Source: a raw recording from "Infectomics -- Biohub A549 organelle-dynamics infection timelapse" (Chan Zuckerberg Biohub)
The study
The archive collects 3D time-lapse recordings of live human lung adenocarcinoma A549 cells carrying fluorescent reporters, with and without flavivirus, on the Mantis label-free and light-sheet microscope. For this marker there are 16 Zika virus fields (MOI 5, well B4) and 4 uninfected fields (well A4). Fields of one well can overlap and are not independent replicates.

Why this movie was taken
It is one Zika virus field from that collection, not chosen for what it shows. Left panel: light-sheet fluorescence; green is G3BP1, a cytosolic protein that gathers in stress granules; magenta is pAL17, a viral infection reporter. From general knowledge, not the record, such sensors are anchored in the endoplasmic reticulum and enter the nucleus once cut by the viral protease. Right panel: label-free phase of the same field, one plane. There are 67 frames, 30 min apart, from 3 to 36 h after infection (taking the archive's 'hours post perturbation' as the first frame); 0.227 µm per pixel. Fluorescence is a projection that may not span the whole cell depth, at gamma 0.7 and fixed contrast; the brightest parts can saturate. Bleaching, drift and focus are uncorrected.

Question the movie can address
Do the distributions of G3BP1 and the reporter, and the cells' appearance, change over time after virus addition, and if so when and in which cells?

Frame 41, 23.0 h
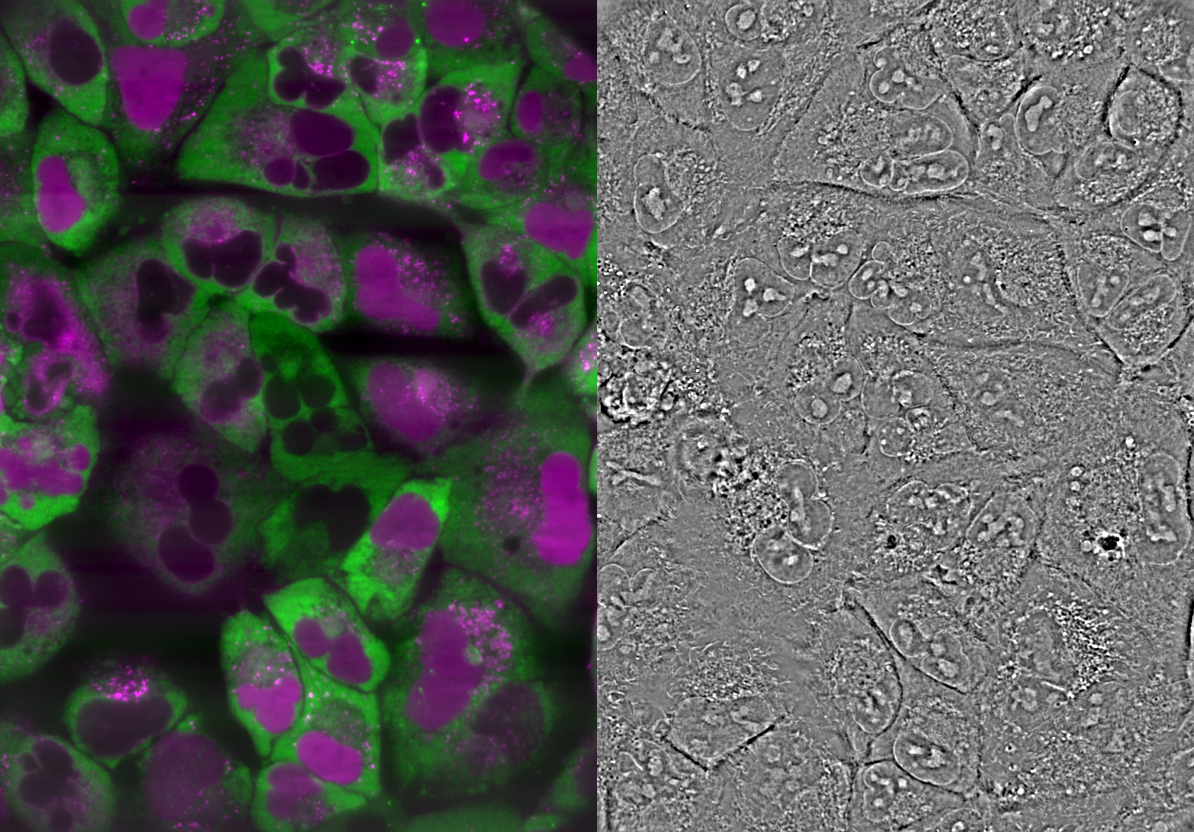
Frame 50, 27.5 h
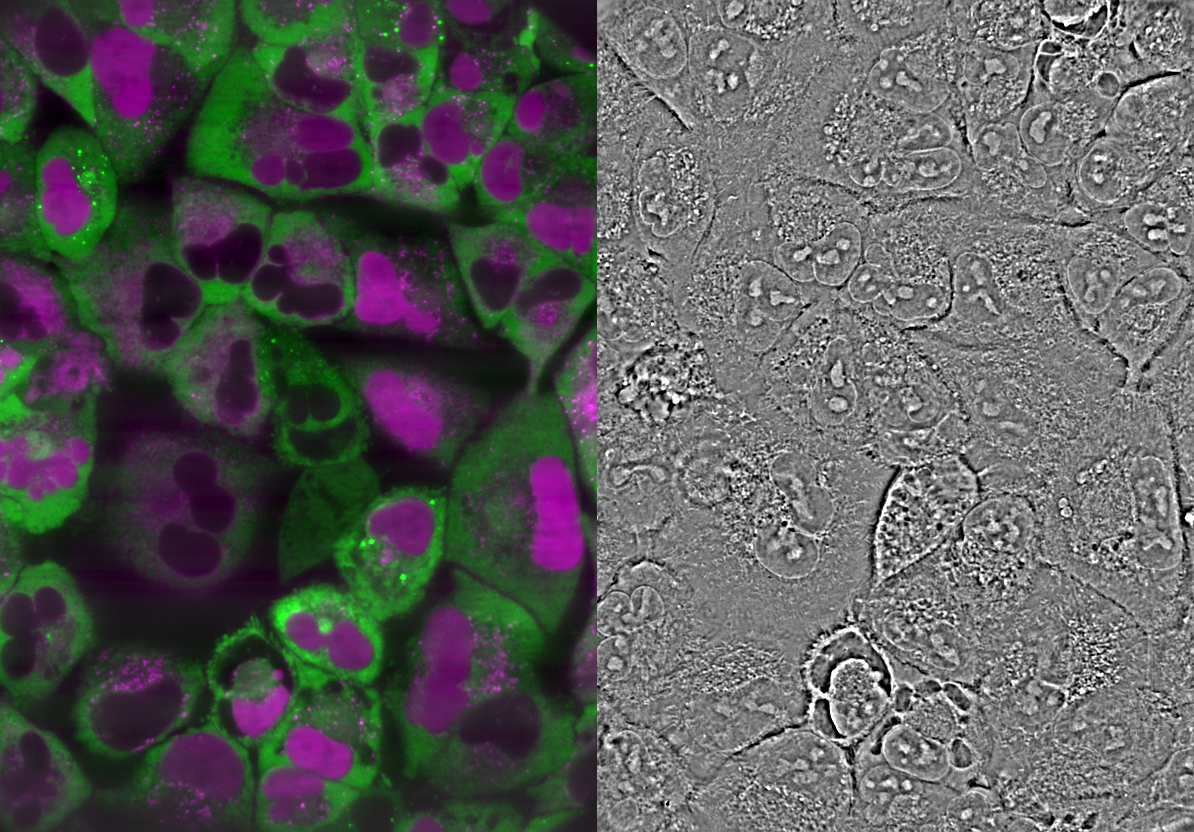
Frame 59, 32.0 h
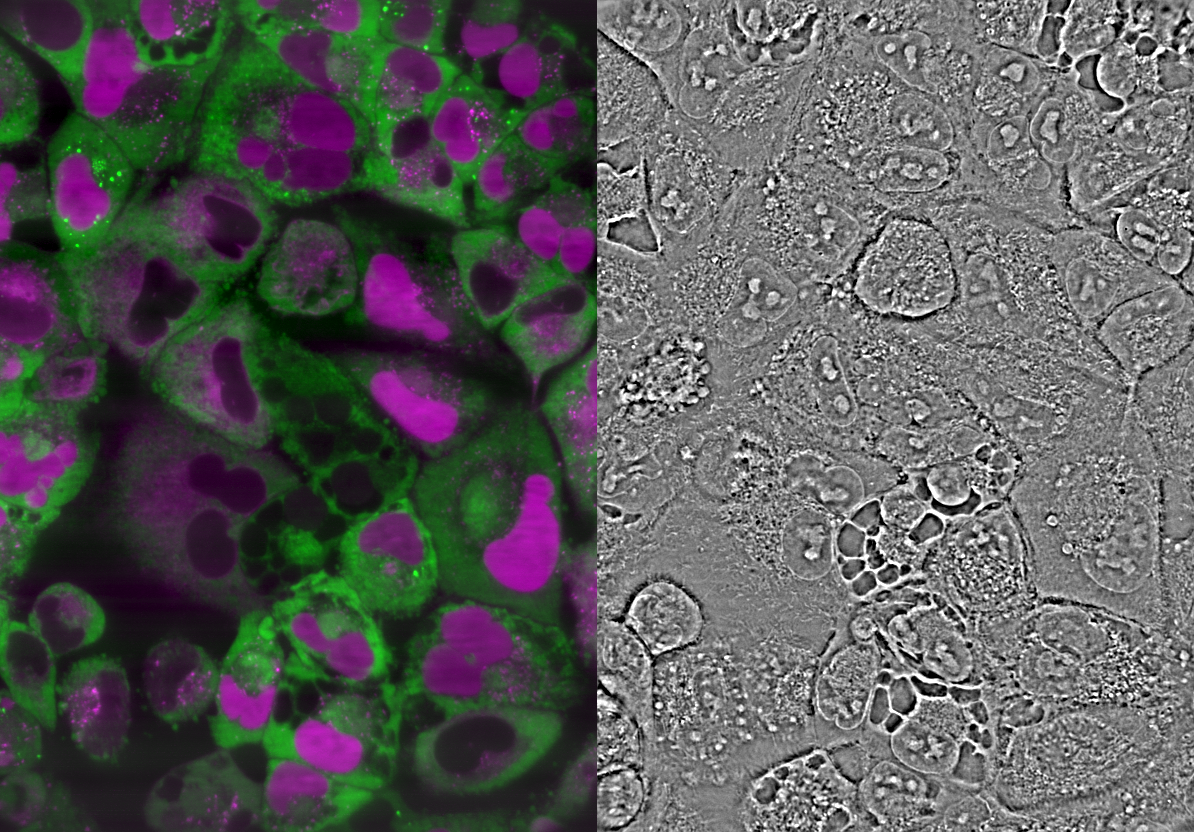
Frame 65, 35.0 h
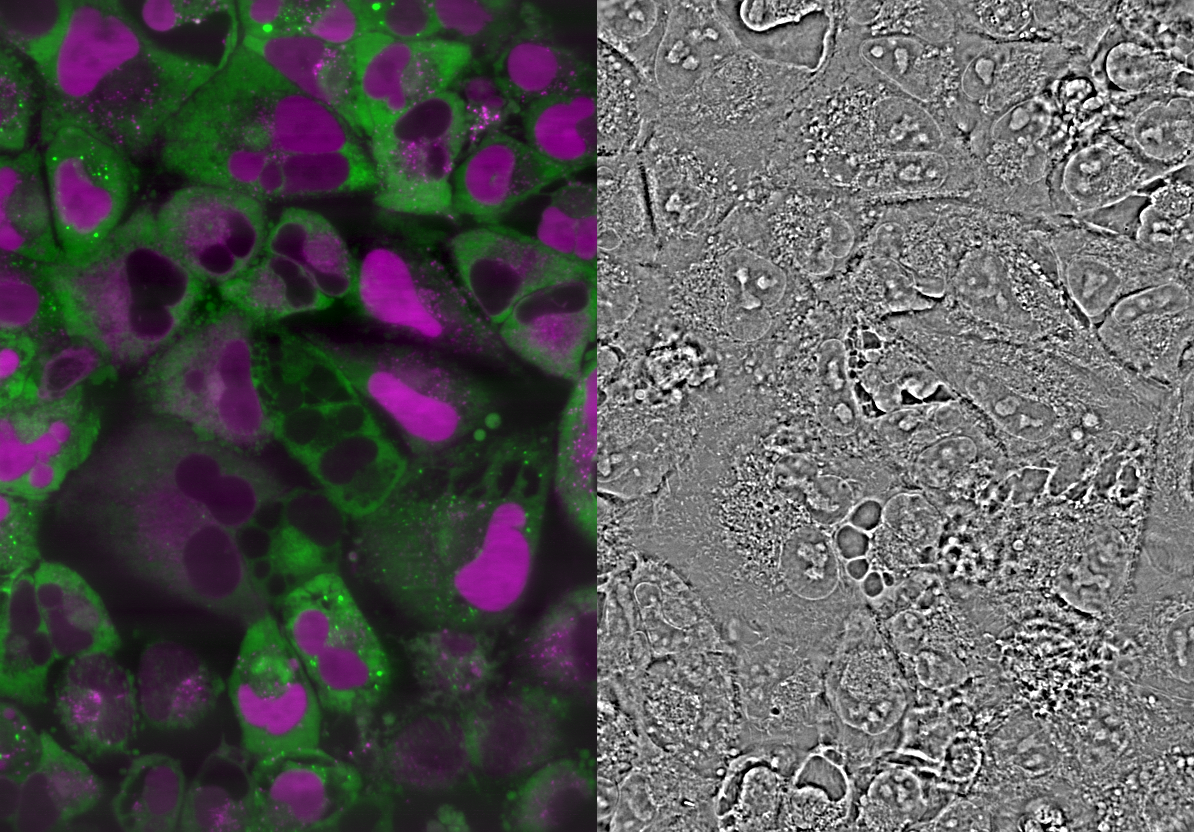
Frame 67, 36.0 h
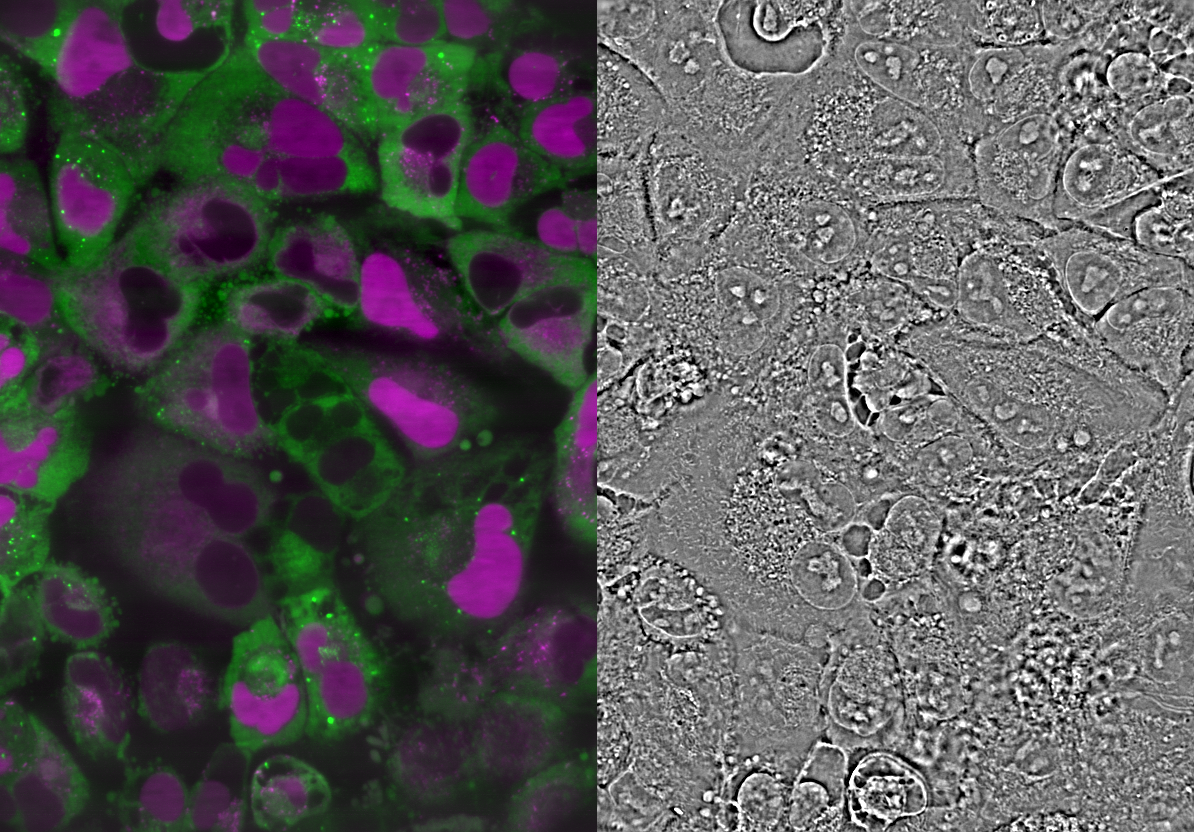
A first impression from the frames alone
Cells with some of the brightest nuclear reporter stay free of foci, vacuoles and death. Seen: both elongated-cell daughters reach very bright nuclear reporter by about 30 h, yet through 36 h they keep smooth outlines, no large vacuoles and no clear G3BP1 foci. The bright G3BP1 cell, with a dimmer nucleus, forms foci from 24 h and fragments by 33 h. Inference: cumulative protease signal does not set damage. The tolerant sisters have low G3BP1, while several early vacuolating or dying cells have high G3BP1, so G3BP1 dose or lineage may tune the outcome. The right-edge cell, with modest G3BP1, still forms foci, so G3BP1 level is not the only factor. Reporter level also affects nuclear brightness.

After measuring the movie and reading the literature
Bright viral reporter does not mean early damage
Two sister cells whose nuclei filled with a bright Zika infection reporter still looked largely healthy when filming stopped, but 10 of the 19 brightest of 58 tracked cells were damaged, and neither reporter brightness, nor G3BP1 level, nor time of reporter rise clearly predicted which.

The description holds for both daughters. An elongated, reporter-rich, low-G3BP1 cell divides at 9.5-10.5 h. Its daughters' nuclei reach 0.48-0.49 by 30 h, yet through 36 h they show no large vacuoles, rounding or clear G3BP1 foci. Late on, the upper one turns granular at one edge. The high-G3BP1 neighbour, with a dimmer nucleus (0.25), forms foci at about 24 h and fragments at 32.5-33 h.

The contrast is selected. Three equally bright cells in the same field (0.49-0.51) vacuolate or die. Across four fields, 10 of the 19 brightest nuclei belonged to damaged cells and 6 to cells with neither foci nor damage.

I scored 58 reporter-positive cells by eye, unblinded. Brightness did not predict damage (stratified p=0.36), though brighter cells leaned towards more of it, and one unstratified test reached p=0.049 in that direction. The reader's narrow point, that signal amplitude alone does not set damage, is compatible with this. 'Cumulative protease signal' was not measured, because brightness depends on starting reporter and published work normalises for it.

G3BP1 level did not predict damage: 13 of 29 high, 10 of 29 low (p=0.50). Three cells with very high G3BP1 carried foci yet stayed intact, and reporter-poor central cells with modest G3BP1 vacuolated early. It did associate weakly with foci (17 of 29 against 11 of 29; p=0.016, 0.046 without discovery cells), where easier detection in bright cells is a likely confounder.

My own timing explanation was tested and only partly survives. The sisters had about 13-17 h of follow-up after nuclear rise; four damaged cells broke down after about 12-22 h. Published A549 cells were just over half dead by 16 h. So two survivors do not show tolerance. But across all 58 cells, early rise did not significantly predict damage: 15 of 32 early, 8 of 26 late (p=0.37-0.54). What decides each cell's fate is untested here.

Projection, shadow stripes and 30-min sampling could hide small or brief foci in the sisters. They are unlikely to hide large vacuoles or death, since phase is independent and nuclear detail stays sharp. Fixed contrast does not saturate these nuclei, but G3BP1 values there are approximate.

Lineage cannot be tested with one pair. All infected fields share a well; in the single uninfected field opened no nuclear filling was seen. The record reports nothing on this.

Verdict: a real observation of familiar single-cell variation. The missing foci are the least explained part, but cells without granules are the majority in published infected cultures.

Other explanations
1. G3BP1 dose sets focus formation but not damage (35% as a contributor; compatible with the above). FOR: stratified p=0.016 for 58 cells, 0.046 without three discovery cells; foci in 17 of 29 high- and 11 of 29 low-G3BP1 cells. AGAINST: unstratified 44-cell tests were not significant (p=0.07, 0.19); no correction for several tests; foci are easier to see in bright cells; scoring unblinded, cells hand-picked. The right-edge cell shows foci at G3BP1 near the sisters' level.
2. G3BP1 dose sets vacuoles or death, the reader's idea (10%). AGAINST: p=0.50, 0.82 without discovery cells; damaged 13 of 29 high, 10 of 29 low. In 002000, three tracked cells at 0.56-0.70 carried foci yet were intact at 36 h. Central cells that vacuolate early had about 0.12-0.19 at two of three sampled points, near the sisters, and almost no reporter. FOR: medians lean that way (0.41 damaged, 0.27 intact, p=0.19, n=44) and the main-field lower cluster fits.
3. Lineage-inherited tolerance (15%). FOR: both sisters behave alike. Untestable: one pair, sharing infection history, G3BP1 and reporter.
4. Foci drive damage (5%). AGAINST: damaged 8 of 28 with foci, 15 of 30 without (odds ratio 0.4, Fisher p=0.11).
5. Late onset of infection (25% as main cause of intact cells). Right direction, not significant: damaged 15 of 32 early, 8 of 26 late.
6. Shadow, focus or projection hides foci in the sisters (15%). FOR: dark stripes cross their edges; depth may be incomplete; 30-min sampling can miss brief foci. AGAINST: texture and nucleoli stay sharp.

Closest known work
Nearest: PMC5850402 (opened, find passages). Same cell line, ZIKV protease-released nuclear reporter, live timing from translocation to death; more than 50% dead in 16 h, about 80% by 40 h, so a surviving minority is known. Left as new: only the joint look at G3BP1 and reporter brightness against fate; the passages read do not do this.
PMC9640912 (opened, find passages): similar ER-anchored reporter, dengue in U2OS; divides nuclear reporter by ER marker and correlates it with ER expansion. No stress granules or fate in passages read.
PMC6613768 (opened, find passages): ZIKV-infected Huh7 at 24 h; about 10% with TIA-1 granules, 1-25% across markers, so most infected cells lack granules. Fixed cells, endogenous proteins.
PMC11236161, PMC5225315, PMC8857493 (abstract openings only): flaviviruses suppress or disassemble stress granules or uncouple stress responses.
PMC9555206 (abstract only): ZIKV vacuoles as a paraptosis signature in neural progenitors.
PMC13036192 (abstract only): G3BP1 overexpression alone can drive granule assembly.

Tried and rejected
Onset-of-rise test: run to check the timing explanation; not significant by 60%-of-plateau, absolute 0.2 or nuclear-to-ring definitions (p=0.41, 0.37, 0.54), and definitions disagree by up to about 12 frames for the same cell. Absolute and relative puncta counts: contaminated by neighbours, debris and texture; kept as positive control. Phase standard deviation as a vacuole score: contaminated; replaced by visual scoring. First 44-cell unstratified test: G3BP1 versus damage p=0.19 (0.44 without discovery cells); nuclear signal at 25 h versus damage area under the curve 0.65-0.68, p=0.10 and 0.049, brighter being more damaged; peak nuclear signal versus foci p=0.049, brighter having fewer foci (0.11 without discovery cells). Cell 13 of 001000 dropped because its track jumped. Ambiguous cells unscored. Mask tracking failed in some frames.

